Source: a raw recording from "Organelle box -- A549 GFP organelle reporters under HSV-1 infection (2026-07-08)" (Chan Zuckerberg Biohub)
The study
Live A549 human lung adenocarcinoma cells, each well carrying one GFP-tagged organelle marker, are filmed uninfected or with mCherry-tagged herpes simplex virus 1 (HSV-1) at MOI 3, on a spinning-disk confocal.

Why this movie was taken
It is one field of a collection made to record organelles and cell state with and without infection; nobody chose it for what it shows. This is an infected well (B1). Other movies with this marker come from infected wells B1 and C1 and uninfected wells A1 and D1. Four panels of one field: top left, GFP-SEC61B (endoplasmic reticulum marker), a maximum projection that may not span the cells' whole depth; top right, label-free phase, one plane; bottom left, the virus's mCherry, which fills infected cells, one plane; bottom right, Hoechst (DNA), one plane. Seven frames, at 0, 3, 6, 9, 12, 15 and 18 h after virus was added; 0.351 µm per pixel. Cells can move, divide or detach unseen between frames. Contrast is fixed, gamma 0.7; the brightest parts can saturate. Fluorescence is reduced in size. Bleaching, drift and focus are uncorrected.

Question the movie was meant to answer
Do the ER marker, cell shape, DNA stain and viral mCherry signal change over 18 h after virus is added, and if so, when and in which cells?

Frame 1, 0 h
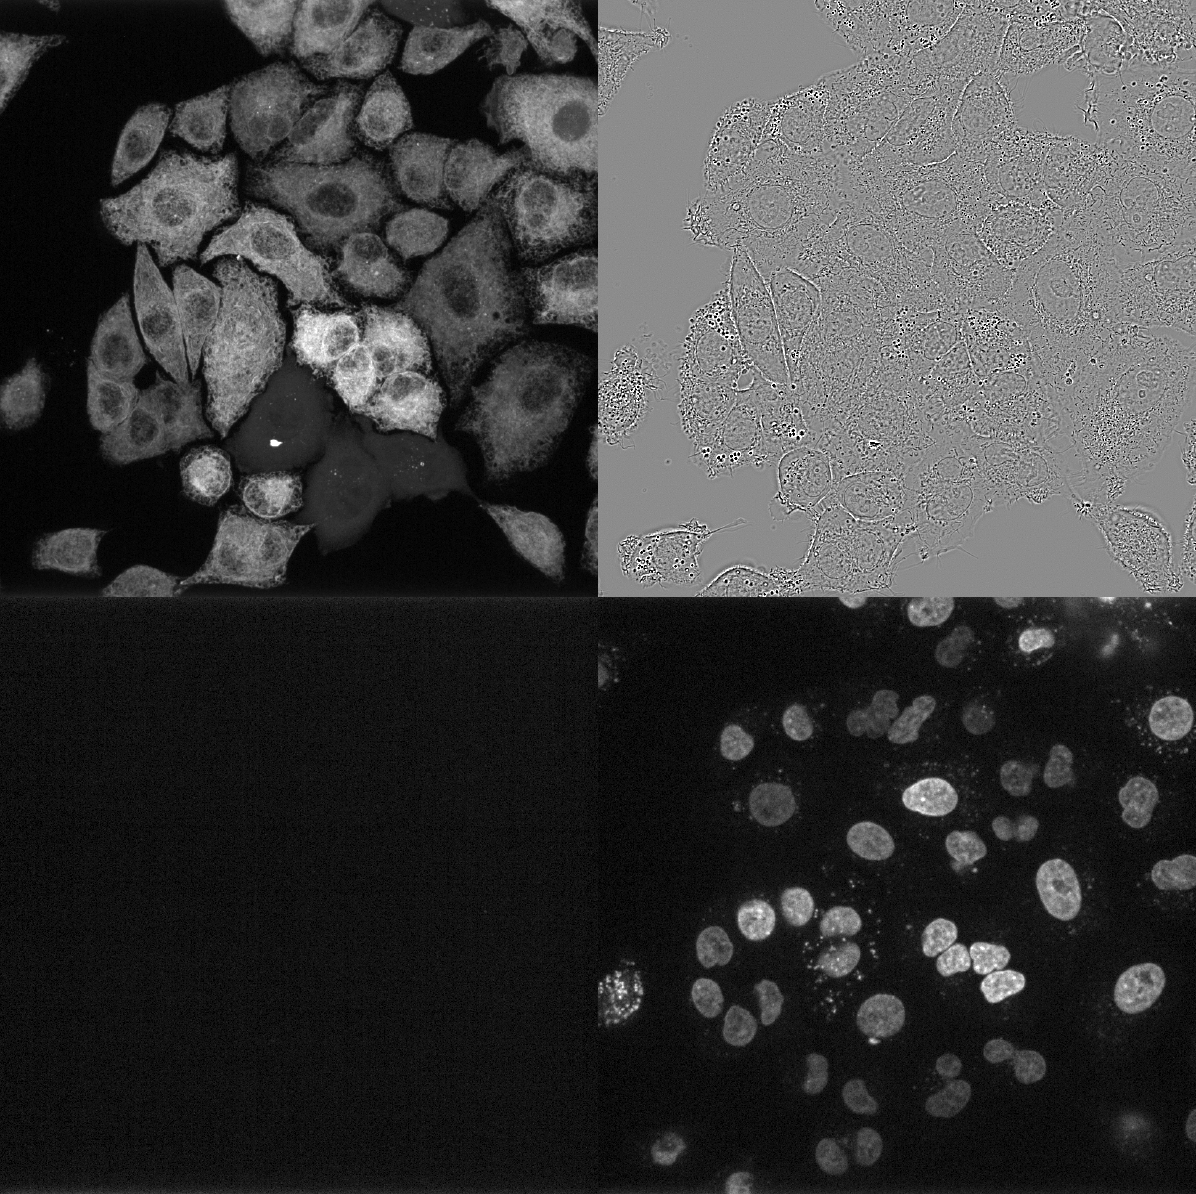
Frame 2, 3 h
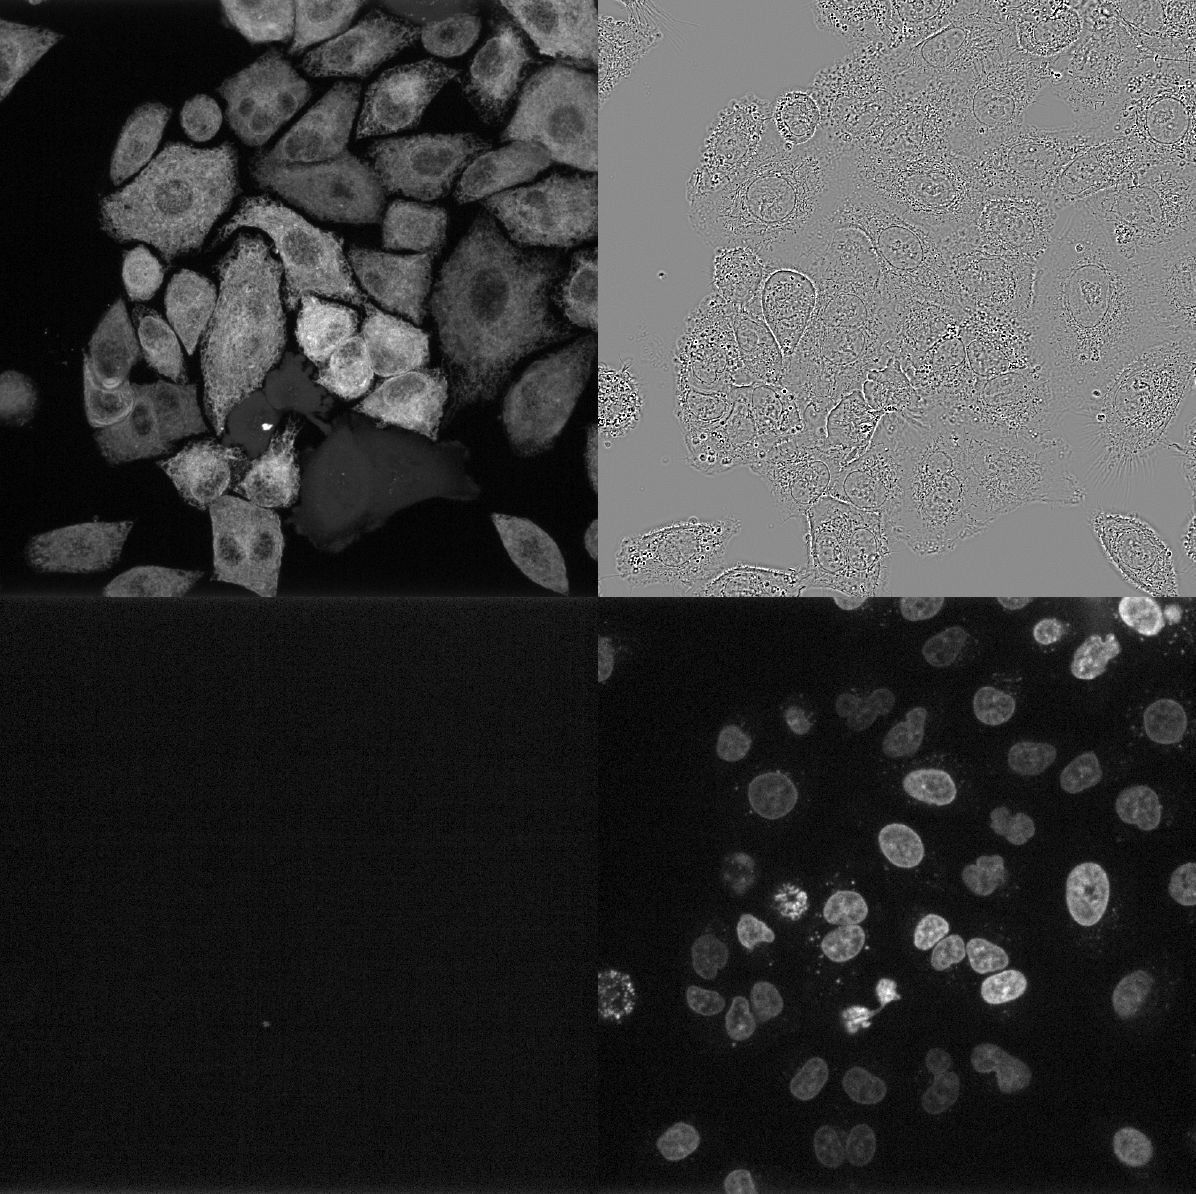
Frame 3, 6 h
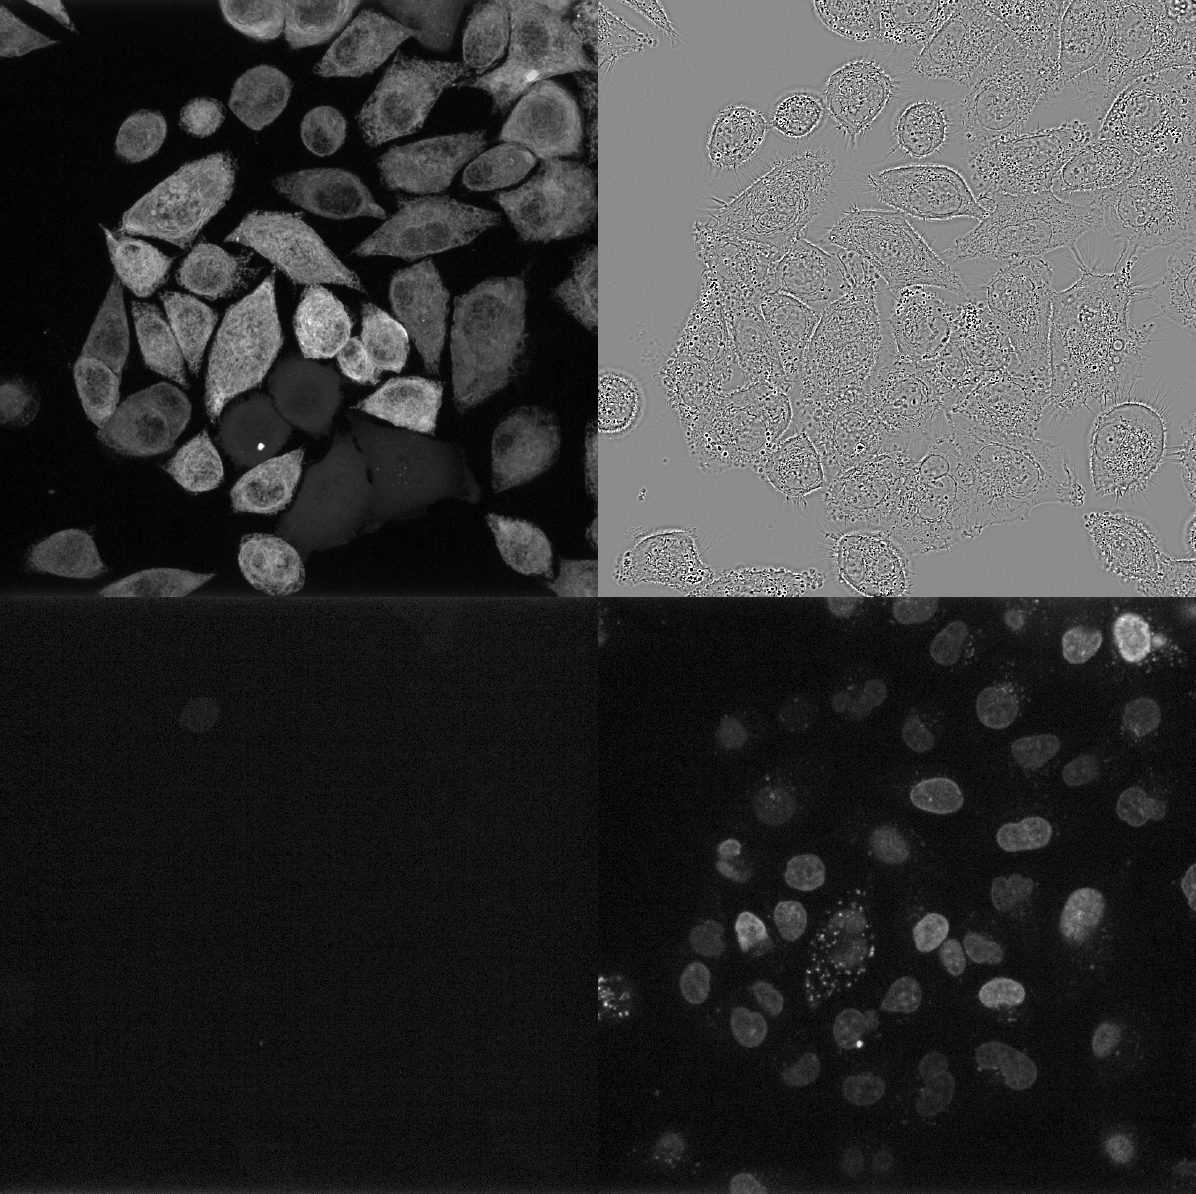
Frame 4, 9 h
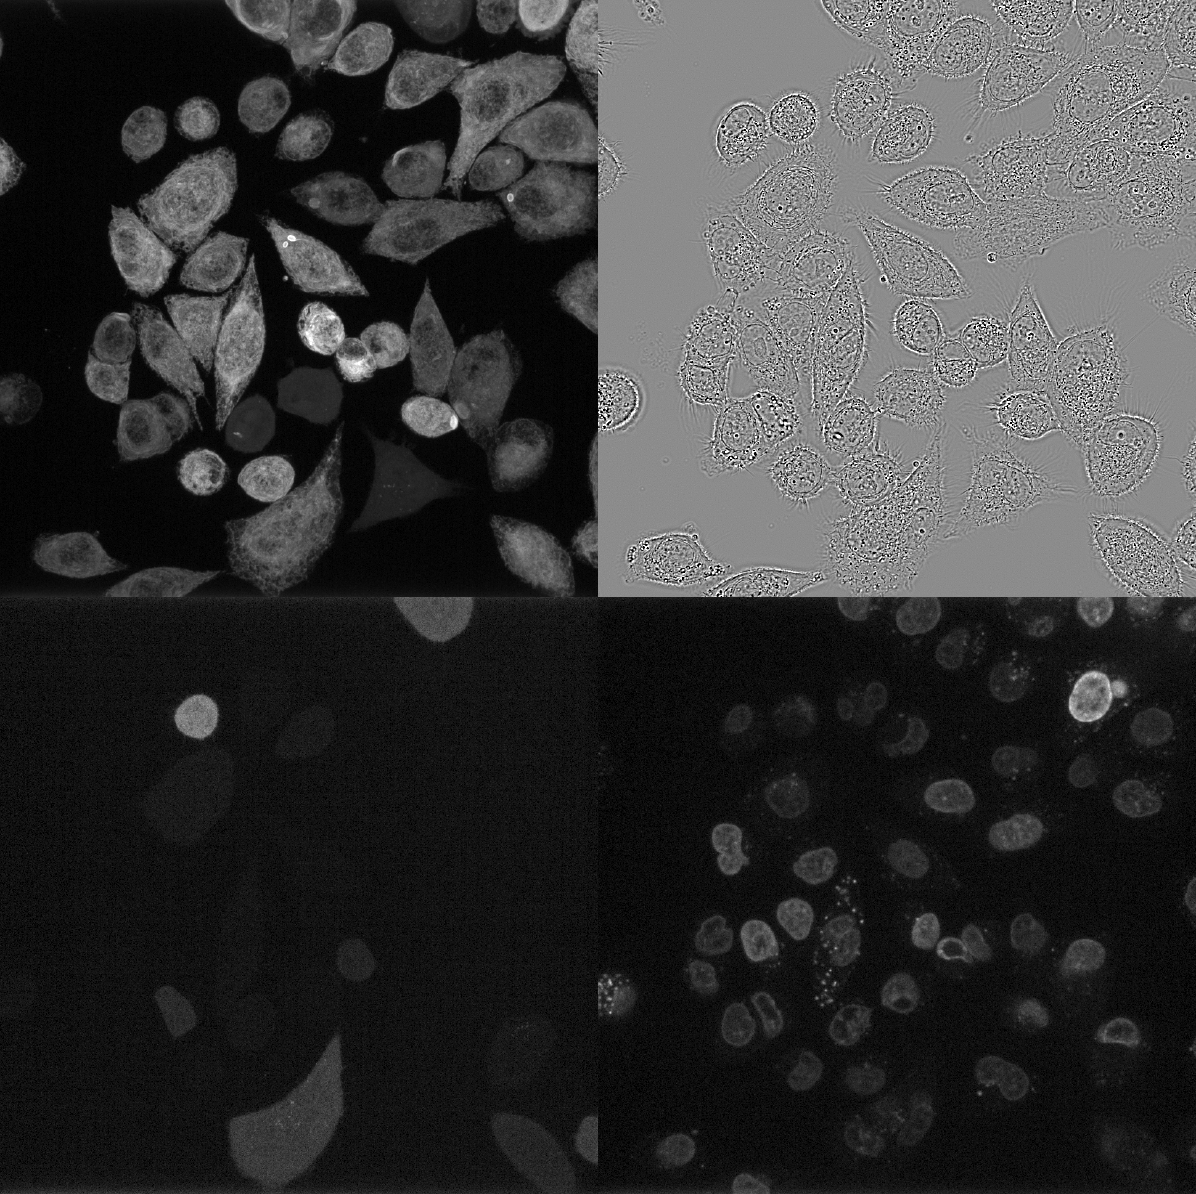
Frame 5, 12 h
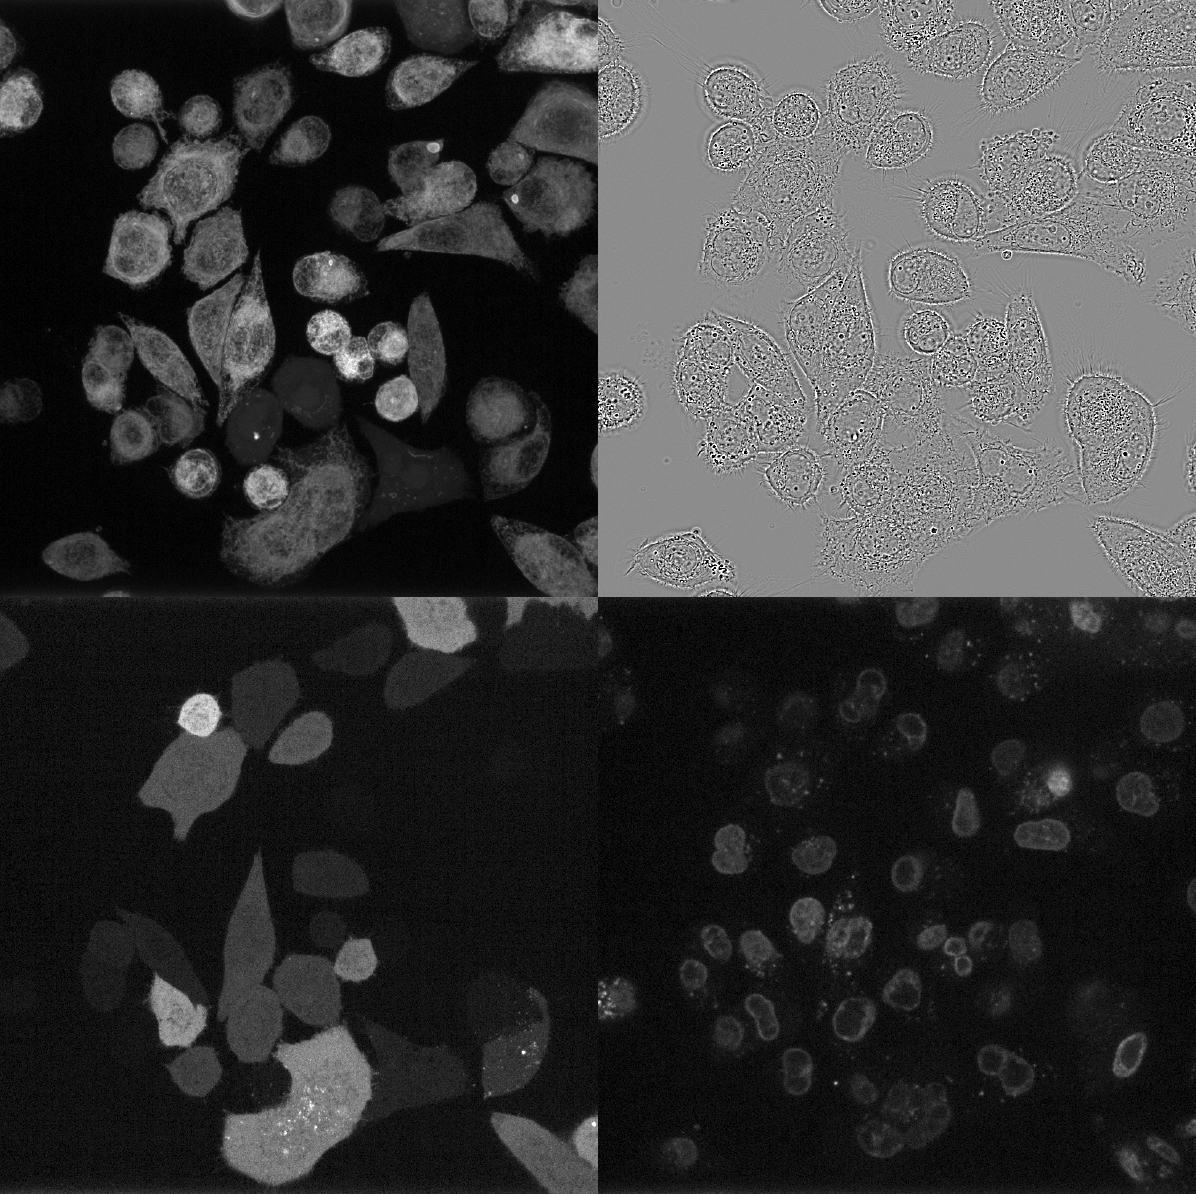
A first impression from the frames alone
Cells contract and gaps open before viral mCherry is detectable in most of them. The frames show cells shortening or rounding between 3 and 6 h, with their SEC61B-labelled ER drawing in, when only two cells are faintly mCherry-positive. Shape then does not track mCherry level: some bright cells are spread and some dark ones are round. Per the notes, covered area falls from about 59% to 50% by 6 h, while uninfected fields spread. Inference: an entry or immediate-early response (Rho/actomyosin, receptor signalling), a soluble factor from neighbours, or an inoculum effect. mCherry needs time to be made and mature, so a dark cell may already be infected.

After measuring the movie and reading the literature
Infected cells shrink before the virus's colour shows
In wells given herpes simplex virus, most tracked lung cells that still lacked the virus's red colour shrank between 3 and 6 hours (44 of 61); 68 of 73 dark cells followed to 18 hours turned red, so the colour probably lags an infection already under way, though this was not tested directly.

What cannot be settled comes first. No virus-free inoculum, inactivated virus, immediate-early reporter or inhibitor is in this dataset, and the record does not say how control wells were handled. Contraction before visible mCherry is seen; its cause is not.

In the main field the area covered by the ER marker falls from 64% at 0 h to 55% at 6 h and 47% at 9 h. All four infected fields, from two wells, lose 15-25% of their starting cover by 6 h; both uninfected fields, one per control well, gain 17 and 41%. Nuclear counts hold while area per nucleus drops, so cells are not simply leaving. Label-free phase agrees in direction but loses less: 5% in the main field by 6 h. Magnified, the ER draws in over thinning margins at 6 h, with clear gaps by 9 h. GFP thresholds therefore exaggerate the early amount, and a maximum projection or phase halo could alter it, but neither explains opposite trends in controls.

Among tracked cells still dark at the later time, 44 of 61 shrank between 3 and 6 h and 47 of 61 grew rounder, against 4 of 15 and 4 of 15 in controls; 34 of 43 shrank between 6 and 9 h. Between 0 and 3 h they did not: 22 of 59 shrank and 31 grew by over 10%. Segmentation of touching cells makes these pairs approximate. mCherry was above threshold in 9 of 113 cells at 6 h and none at 3 h. Of dark cells followed on, 39 of 90 were positive at 9 h, 55 of 82 at 12 h and 68 of 73 at 18 h. Shape at 6 h did not significantly predict later mCherry.

The best reading, by inference, is that most dark cells were already infected and mCherry lagged. A published timestamp virus at MOI 3 shows ICP0 at 2-3 h, then rounding around late-reporter onset; ICP0 is reported to dismantle microtubules. HeLa imaging put HSV-1 cytopathic change at 8-10 h, so 6 h here is somewhat early. The delay until after 3 h speaks against an immediate entry or handling shock, though a slow inoculum effect stays possible. A bystander factor is unlikely, but spread between cells before 18 h could inflate the final count. A Hoechst rim test for infection in dark cells failed, because one control scored as high.

What is left as new is modest: timing and numbers for A549, and a practical warning that in these fields a dark cell at 6 h should not be called uninfected.

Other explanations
1. Inoculum, medium or handling effect (about 14%). For: the record does not say whether controls had virus-free inoculum; condition is confounded with well; weak shape-mCherry link. Against: no single-cell contraction at 0-3 h (22/59 shrank), then 44/61 at 3-6 h and 34/43 at 6-9 h; a handling shock should come first. A slow inoculum effect is not excluded.
2. Entry, receptor signalling or incoming tegument without new viral expression (about 5%). For: GFP field area is already slightly down at 3 h in 3 of 4 infected fields, phase in 4 of 4, while controls spread. Against: single cells show no contraction at 0-3 h. Inactivated virus would decide.
3. Soluble factor from neighbours acting on uninfected cells (about 4%). For: dark cells contract. Against: few emitters early (9/113 at 6 h) and 68/73 dark cells become positive. Spread from neighbours before 18 h may inflate that.
4. Artefact (about 2%). Bleaching and GFP threshold can exaggerate the fall, the projection may miss tall cells, phase halos enlarge cells. Against: phase agrees, nuclei counts are steady, shifts small, controls imaged in the same layout rise.

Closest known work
Nearest: PMC7948757 (opened by passages): eYFP-ICP0/gC-mCherry HSV-1 at MOI 3 in fibroblasts; ICP0 from 2-3 h, microtubules detach at stage 2, cells start to round at stage 3 as gC-mCherry appears. Same: morphology changes after viral expression begins and around late-reporter onset. Left as new: covered-area and paired-cell numbers in A549 from 0 h, and that a fill-type mCherry lags contraction in this dataset.
PMC6249643 (opened by passages): HSV-1-GFP HeLa, MOI 10, label-free CPE from 8-10 h. Same: live CPE with reporter. Differs: later onset; order relative to reporter not addressed in passages read.
PMC2882321 (opened by passages; abstract): ICP0 dismantles microtubules from its early cytoplasmic phase; candidate mechanism, untested here.
PMC10374626 (opened by passages): a smaller, rounder HeLa subpopulation has higher viral expression; fixed cells; A549 also used.
PMC5676043 (opened by passages): live single-cell HSV-1; cell cycle, motility and density predict expression; no contraction-before-reporter result in passages read.
PMC13508796 (opened by passages): equine viruses including EHV-1, label-free changes at 1-2 h in other cells.

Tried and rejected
Hoechst rim-to-centre index as separate mark of infection in dark cells: failed, control D1_3 scores about the same and focus shifts as cells round. Pooled mCherry excess at 6 h: 0.04-1.18 grey levels, not separable from 0.5-0.75 in some zero-time and control fields. Contraction from time zero in single cells: not found at 0-3 h. Mean per-cell area in controls: unreliable because confluent cells merge; area per nucleus and paired links used instead, the latter still noisy. Searches for contraction by UV-inactivated HSV or through Rho/ROCK gave no direct match.

